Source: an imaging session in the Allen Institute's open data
# At rest, inputs to visual cortical dendrites keep their strength and lose most of their tuning

Nineteen minutes into this session the mouse stopped running, and for the next 24 minutes it hardly moved. The gratings on the screen carried on. The synapses under the microscope carried on responding too, and on average they responded at least as strongly as before. What they conveyed had changed. While the mouse was active, different inputs answered different directions of motion. At rest they tended to rise and fall together about once a second, and most of their selectivity was gone. When the mouse stirred, much of it came back.

The experiment was built to look for responses to surprising stimuli. In this animal, behavioural state mattered more than surprise did.

## The system and the experiment

A neuron in visual cortex collects thousands of excitatory synapses on its dendrites. Each delivers glutamate from another neuron, with that neuron's own preferences. Fluorescent glutamate sensors on the dendritic membrane can report these deliveries one synapse at a time (Nature Methods, 2025; PMC12904790). They show what a neuron is being told, before it decides whether to fire.

Here a SLAP2 microscope, a fast two-photon instrument that scans only chosen strips of tissue, followed dendrites in two planes of the left visual cortex of a seven-month-old male mouse. One plane held 41 active sites on spiny branches; I call it the dendrite plane. The other, the soma plane, held 71 sites on branches around what appears to be a cell body. The branches may all belong to one pyramidal neuron, but the records give neither cell type, depth nor sensor. I take the signal to be glutamate because it comes in spine-sized flashes about 40 ms wide. A site is roughly a synapse, although a few adjacent sites probably share one. Responses are given as percentage changes in fluorescence.

The mouse was free to run on a wheel and watched for 66 minutes, with no task. A large drifting grating appeared every 0.7 seconds and lasted about 0.37 seconds. Three random blocks mixed 15 directions with blank screens. Between them came two oddball blocks, in which one standard direction filled 94% of the slots: 0° in the first and 90° in the second. Two deviant directions and a blank took 2% each. Small patches for mapping receptive fields ended the session.

I use "rest" for stillness more than 45 seconds after the last bout of movement, which covered about 28 minutes. "Active" covers running and the shorter pauses between bouts. There is no pupil or EEG record, so rest could mean calm wakefulness, drowsiness or some sleep.

## Inputs fall into step as the mouse settles

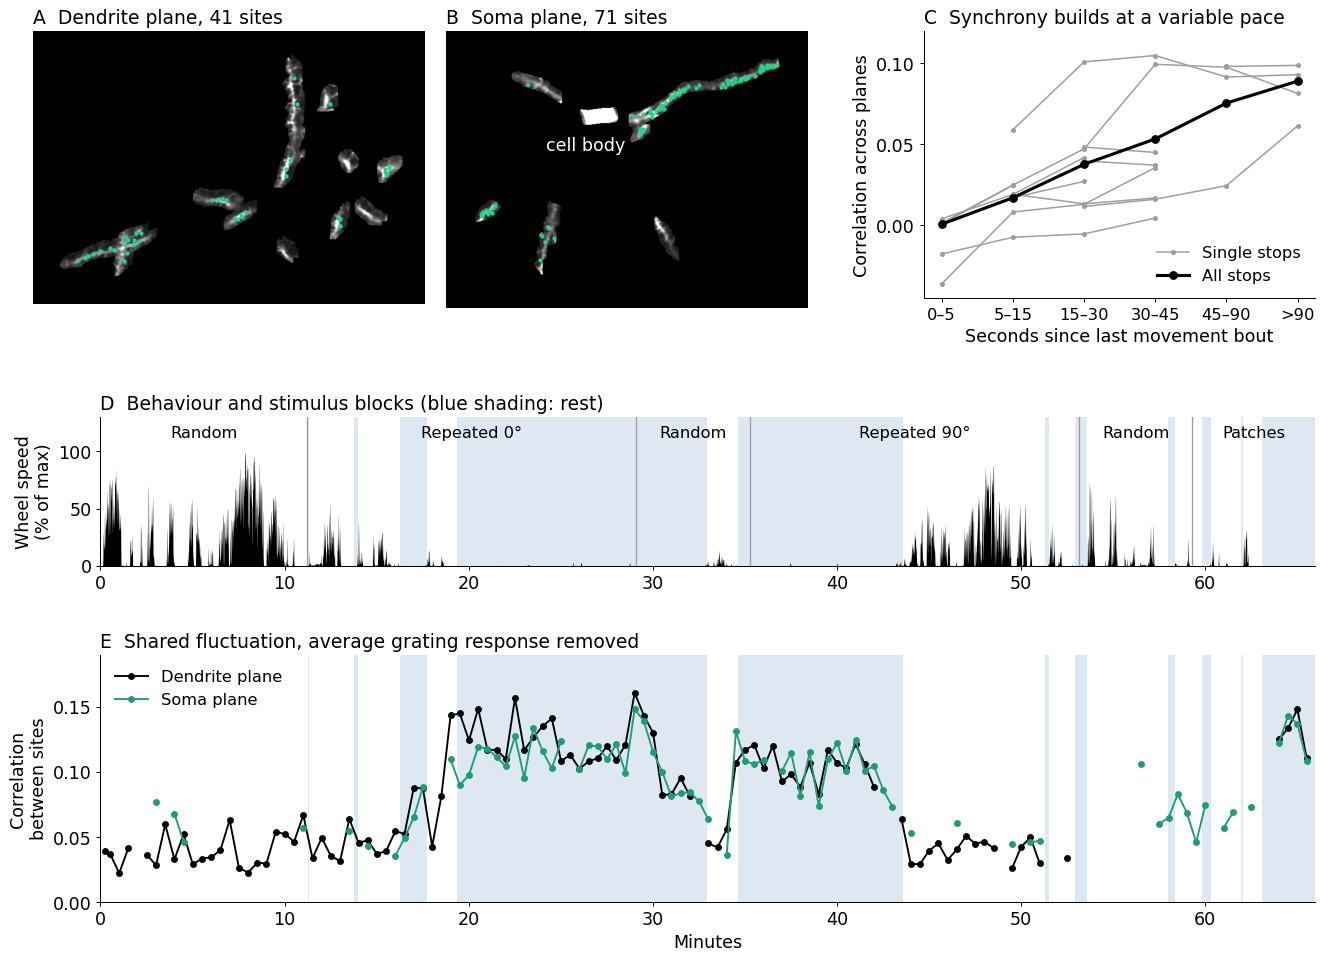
The figure shows the two planes, with sites in green, and the course of the session. Gaps are stretches without usable imaging.

With the average response to each grating set aside, two well-separated sites in the dendrite plane had a correlation of 0.05 in the active mouse and 0.12 at rest. In the soma plane the rise was from 0.07 to 0.11. Of 112 sites, 111 became more correlated with the others. Weak pairwise links add up when a dendrite sums many inputs. The average signals of the two planes correlated at 0.11 in the one minute of running that both captured, 0.43 during pauses and 0.66 at rest. The shared fluctuation was slow, with 80% of its power below 2 Hz and the closest agreement between planes near 1 Hz.

Stopping was not enough to produce it. In the first five seconds after a bout, sites in different planes were uncorrelated. On average their correlation reached 0.04 after 15 to 30 seconds, 0.08 after 45 to 90 seconds and 0.09 thereafter. But the cortex kept no fixed schedule, and the later values rest on only four long stops. After the bout that ended near minute 19, synchrony was complete within 30 seconds. After another, it was still absent at 45 seconds. Two spells of stillness can look the same on the wheel while the dendrites receive quite different input.

The sensor lost about half its brightness over the session, but that cannot explain the change, which ran both ways. In the first oddball block the mouse settled, and correlation in the dendrite plane rose from 0.06 to 0.12. In the second it roused itself, and correlation fell from 0.10 to 0.04. Synchrony also broke during a minute of fidgeting near minute 33, having begun to sag two minutes before the mouse moved. Brain motion is a poor explanation, since synchrony was highest when the animal was stillest. Some of the shared signal may be glutamate spilling from nearby synapses, but large, discrete flashes also came together across the planes.

From other work, cortex is known to synchronize at low arousal and to desynchronize during running. Norepinephrine helps drive the desynchronization, and its action on astrocytes helps bring synchrony back (Nature Neuroscience, 2023; PMC10089924). The uneven build-up here probably follows the ebb of such neuromodulation, though none was measured.

## In the active mouse, the dendrites receive a mixture of directions

Over all active periods, gratings raised the signal at 86 of the 112 sites and lowered it at six. The average response was slow. It got under way at about 140 ms and peaked at 430 ms, just after the grating had gone.

Responses depended on direction at 35 of the 41 sites in the dendrite plane. The soma plane, with fewer than half as many usable presentations, had 20 tuned sites out of 71. The 41 sites together identified which of the 15 directions had appeared on 32% of single, held-out presentations, where chance is 7%.

No orientation dominated. The 55 tuned sites divided 9, 15, 15 and 16 among four equal ranges of orientation. Nearby sites were no more alike than distant ones, apart from those close enough to share light. Their tuning curves correlated at about zero, while a site's own curve repeated at 0.53. This agrees with the view that neighbouring synapses in mouse cortex are grouped more by receptive-field overlap than by orientation (Nature Communications, 2021; PMC8239006). Receptive fields were mapped largely at rest, and only four sites had clear ones, all at one edge of the mapped area, so that half of the idea went untested.

The likely basis is that each branch samples axons from many differently tuned neurons. Any sharp preference in the receiving cell would have to come from synaptic strengths, inhibition, its firing threshold or inputs that were not seen.

## Rest removes most of the tuning and spares the total

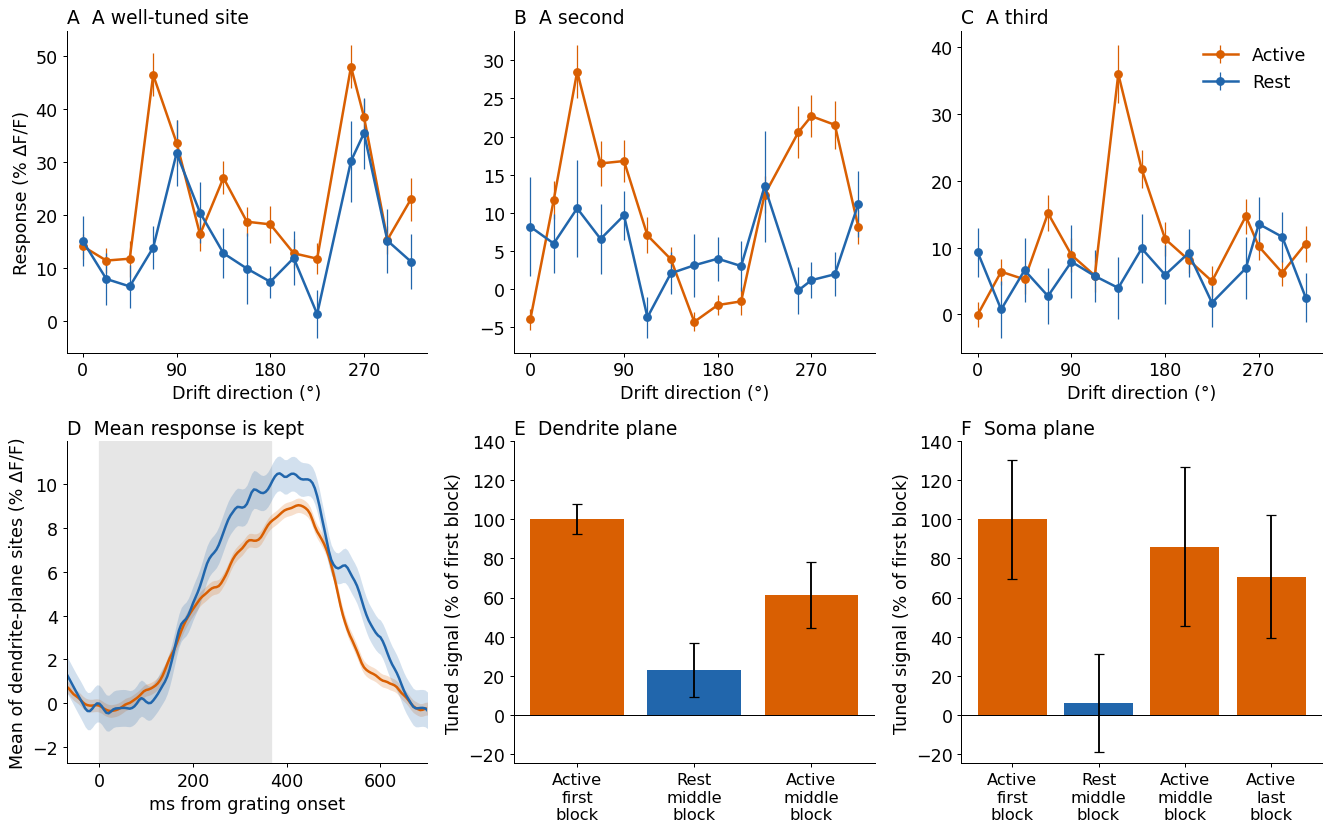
The top row shows three of the best-tuned sites. The first kept much of its tuning at rest, and the other two lost theirs. Loss was the rule. With 284 presentations in each state, typically 16 sites in the dendrite plane were detectably tuned in the active mouse and only one at rest. Pauses alone gave 13, so tuning did not require running.

The total response did not shrink. Averaged over directions and sites, it was 6.2% when active and 7.2% at rest in the dendrite plane, and 6.5% and 7.0% in the soma plane. With equal numbers of gratings in random order, about as many sites responded at rest as in the active mouse, 99 against 96.

Tuning was not merely hidden by the larger fluctuations. The lower bars, with 95% confidence intervals, show the tuned signal. This is how strongly the sites reproduced the direction-specific pattern they had shown in the first block, a measure that added noise does not shrink. At rest it fell to 23% of its starting value in the dendrite plane, and to 6%, indistinguishable from zero, in the soma plane. These resting values come from under five minutes of the middle random block, but the oddball blocks agree. In both planes, the pattern that distinguished the two standards shrank at rest to about an eighth of its active size.

The fidgeting at minute 33 provides the best test, because it fell inside that middle block. In this short active spell the tuned signal recovered to 61% in the dendrite plane and 86% in the soma plane (both p < 0.002 against rest in the same block). Baseline brightness hardly changed. The incomplete recovery leaves room for some real decline over the session. Adaptation to the preceding standard is not the main cause, since directions far from that standard also lost most of their signal. Some information did survive rest: direction could still be read out from the dendrite plane on 12% of presentations, against 22% from an equal number of active ones.

My reading is that a grating shown to the resting cortex mostly triggers a general wave of activity, which recruits presynaptic neurons with little regard to their preferences. In the active cortex, it drives a selective few more strongly. One rival remains open. Drooping eyelids or a shifted gaze could degrade the image in a drowsy mouse. The undiminished total response argues against simple eye closure, but does not exclude a poorer image.

## In the active mouse, repetition weakens input in one plane, and deviants show no clear bonus

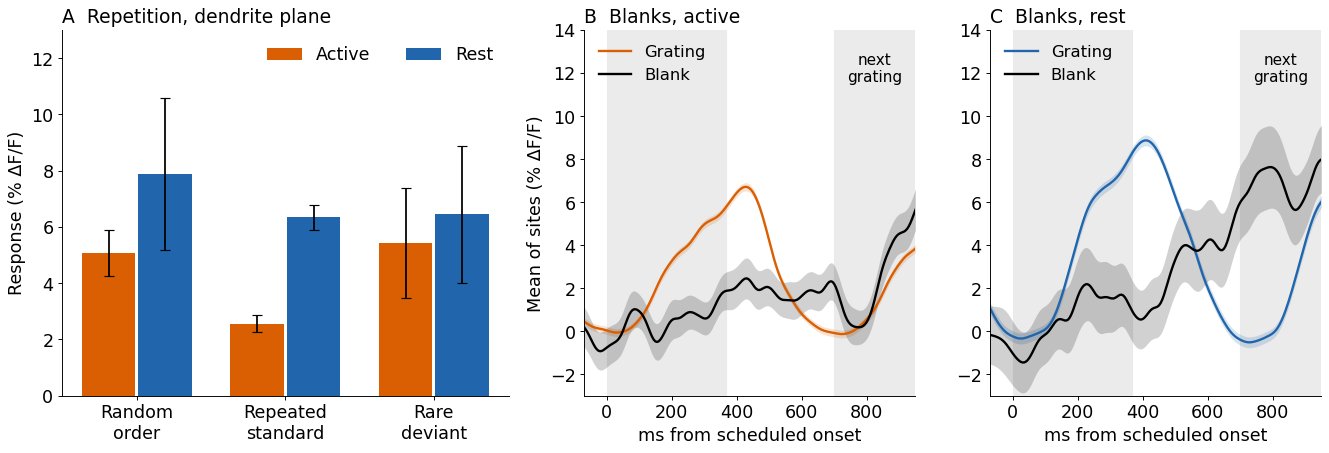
In the active mouse, the 0° and 90° gratings evoked 5.1% in the dendrite plane when they came in random order. As repeated standards they evoked 2.6%, half as much. Deviants evoked about 5%. They exceeded the standards shown around the same time by 2 to 3 percentage points, which with only 47 deviants is at the edge of significance. They did not exceed gratings in random order. No single site responded reliably more to a direction when it was a deviant.

At rest the standard evoked 6.4% and so did the deviants. The response to the very same standard was thus more than twice as large at rest, and this held in both oddball blocks: 6.1% against 2.2% in the first, and 6.7% against 2.8% in the second. An observer who ignored behaviour would have seen the response grow with repetition in one block and shrink in the other.

Two results limit this finding. The deviants' advantage over standards did not differ reliably between states. Also, the soma plane showed no weakening with repetition even in the active state, with 5.6% for standards and 5.9% in random order. It was seldom usable during running, so this may reflect either different inputs or a different sample of behaviour.

Adaptation in the tuned neurons that supply the dendrite would account for the pattern. A repeated grating tires the cells that prefer it, and a deviant finds fresh ones. An unselective wave would treat both alike, as seen at rest. Electrode recordings in mouse visual cortex have found early adaptation in layer 4 and a later, true enhancement for deviants in layers 2 and 3 (a 2023 preprint; PMC10153128). These inputs show only the first of the two, although a modest enhancement could have been missed.

## At rest, input climbs back by itself when a grating is skipped

When a standard was left out, the inputs gave no clear signal at the time the response was due. In the dendrite plane of the active mouse the signal rose by 1.7%, much like the 1.2% for a blank in a random block.

The states differed later, as the two right-hand panels show. Each grating was normally followed by a trough about 700 ms after its onset. After a blank at rest, the signal climbed instead. Between 630 and 780 ms, a window that just overlaps the next grating, it stood 5.8% above the usual trough (95% interval 2.9 to 9.0; 56 blanks). In the active mouse it reached only 1.4%. Both planes showed this difference between states.

Most of that climb was a return to normal. At rest the trough lay about 4% below the average level of input, and the signal after a blank did not reliably overshoot that average (p = 0.3). In the active mouse it stayed below average until the next grating came.

The climb is unlikely to report a missing standard, since it was the same size in oddball and random blocks, 6.0% and 5.6%. In sleeping or anaesthetized rats, cortex alternates by itself between active and silent phases (Frontiers in Systems Neuroscience, 2021; PMC7900541). Here too, the fluctuation near 1 Hz did not need the gratings' beat, for it continued at rest during the much faster patches. My guess is that gratings set the timing of waves that the resting cortex would produce anyway. Each is followed by a lull, and when one is skipped, spontaneous activity resumes.

## Running raises the background and affects sites unequally

Running did not simply amplify visual input. Compared with pauses in the same blocks, it raised the overall signal at 16 of the 41 sites in the dendrite plane and lowered it at two. Yet the step from grey screen to grating became smaller at seven sites and larger at only three, because the signal stayed higher between gratings.

Individual sites moved in opposite directions. At the extremes in the first block, one fell from a response of 28% during pauses to 10% during running, while another rose from 1% to 14%. Direction could be read out slightly better during running, on 34% of presentations against 29%, a small difference beside the loss at rest.

Running probably acts differently on the various neurons that supply a dendrite, and adds steady release from some of them. This is the finding most exposed to artefact, because running can shift the plane of focus.

## Three inputs that break the pattern

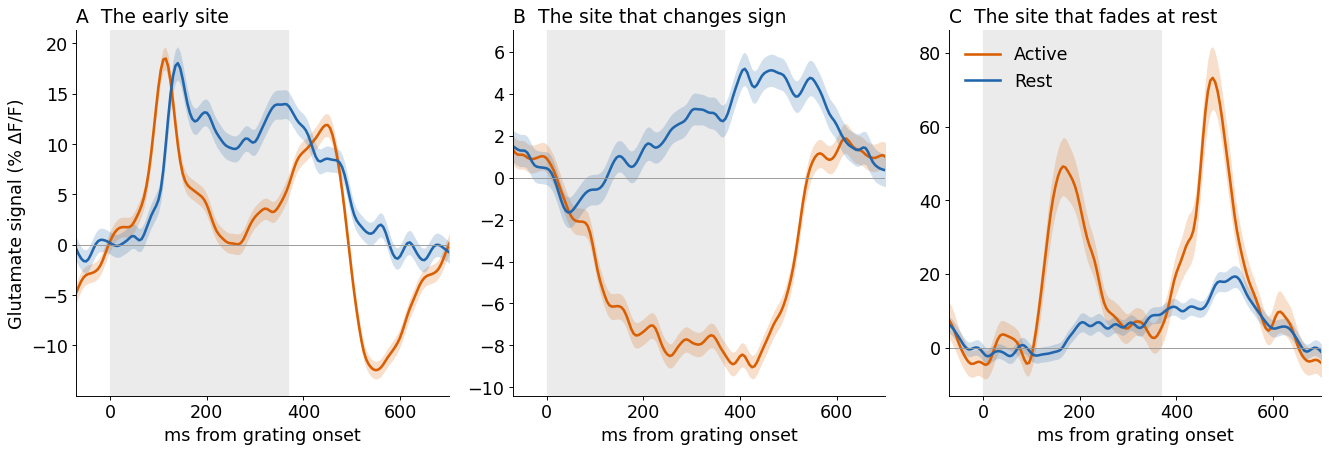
One site was far quicker than the average. It gave a sharp peak 115 ms after grating onset, before the mean response had properly begun. About 180 ms after the grating ended, it dropped 12% below its starting level, a dip that did not follow blanks. At rest its peak was as tall but came 25 ms later, and the dip almost vanished. Its speed suggests an axon from the thalamus or layer 4, which is a guess. If so, rest has already altered the signal at an early stage of the pathway.

A second site worked backwards. In the active mouse its signal fell by about 7% during gratings and rose in each grey gap. The fall was deeper during running, 11%, than during pauses, 4%. About half of it also occurred on blanks, so part may be a fading response to the previous grating's end. At rest the same gratings raised its signal by 3%, and this reversal appeared in all three blocks in which it was recorded in both states. Five of the six sites with negative responses changed sign at rest. Their parent neurons may be held down by visually driven inhibition in the active state and swept along by the general wave at rest, though glutamate spilling from neighbours would look similar.

A third site, in the soma plane, was a strong input that lost most of its response. In the active mouse it answered the 90° standard with two bursts, at 170 and 475 ms. The second came about 110 ms after the grating disappeared and reached 73%. It may be a response to the grating's end, although the 0° standard gave one broad hump instead. At rest the peak was only 19%. Across all gratings this site's response fell from 27% to 8%, close to the average of all sites. Not every strong input faded: another in the same plane gave 27% when active and 28% at rest.

Rest therefore did not make all inputs alike, but it removed most of what they said about direction. That is the main lesson of this one session in one animal. The mean glutamate response to gratings in random order barely distinguished the two states, while the pattern across synapses did. The neuron's firing was not available, so what it made of the two kinds of input remains unknown.

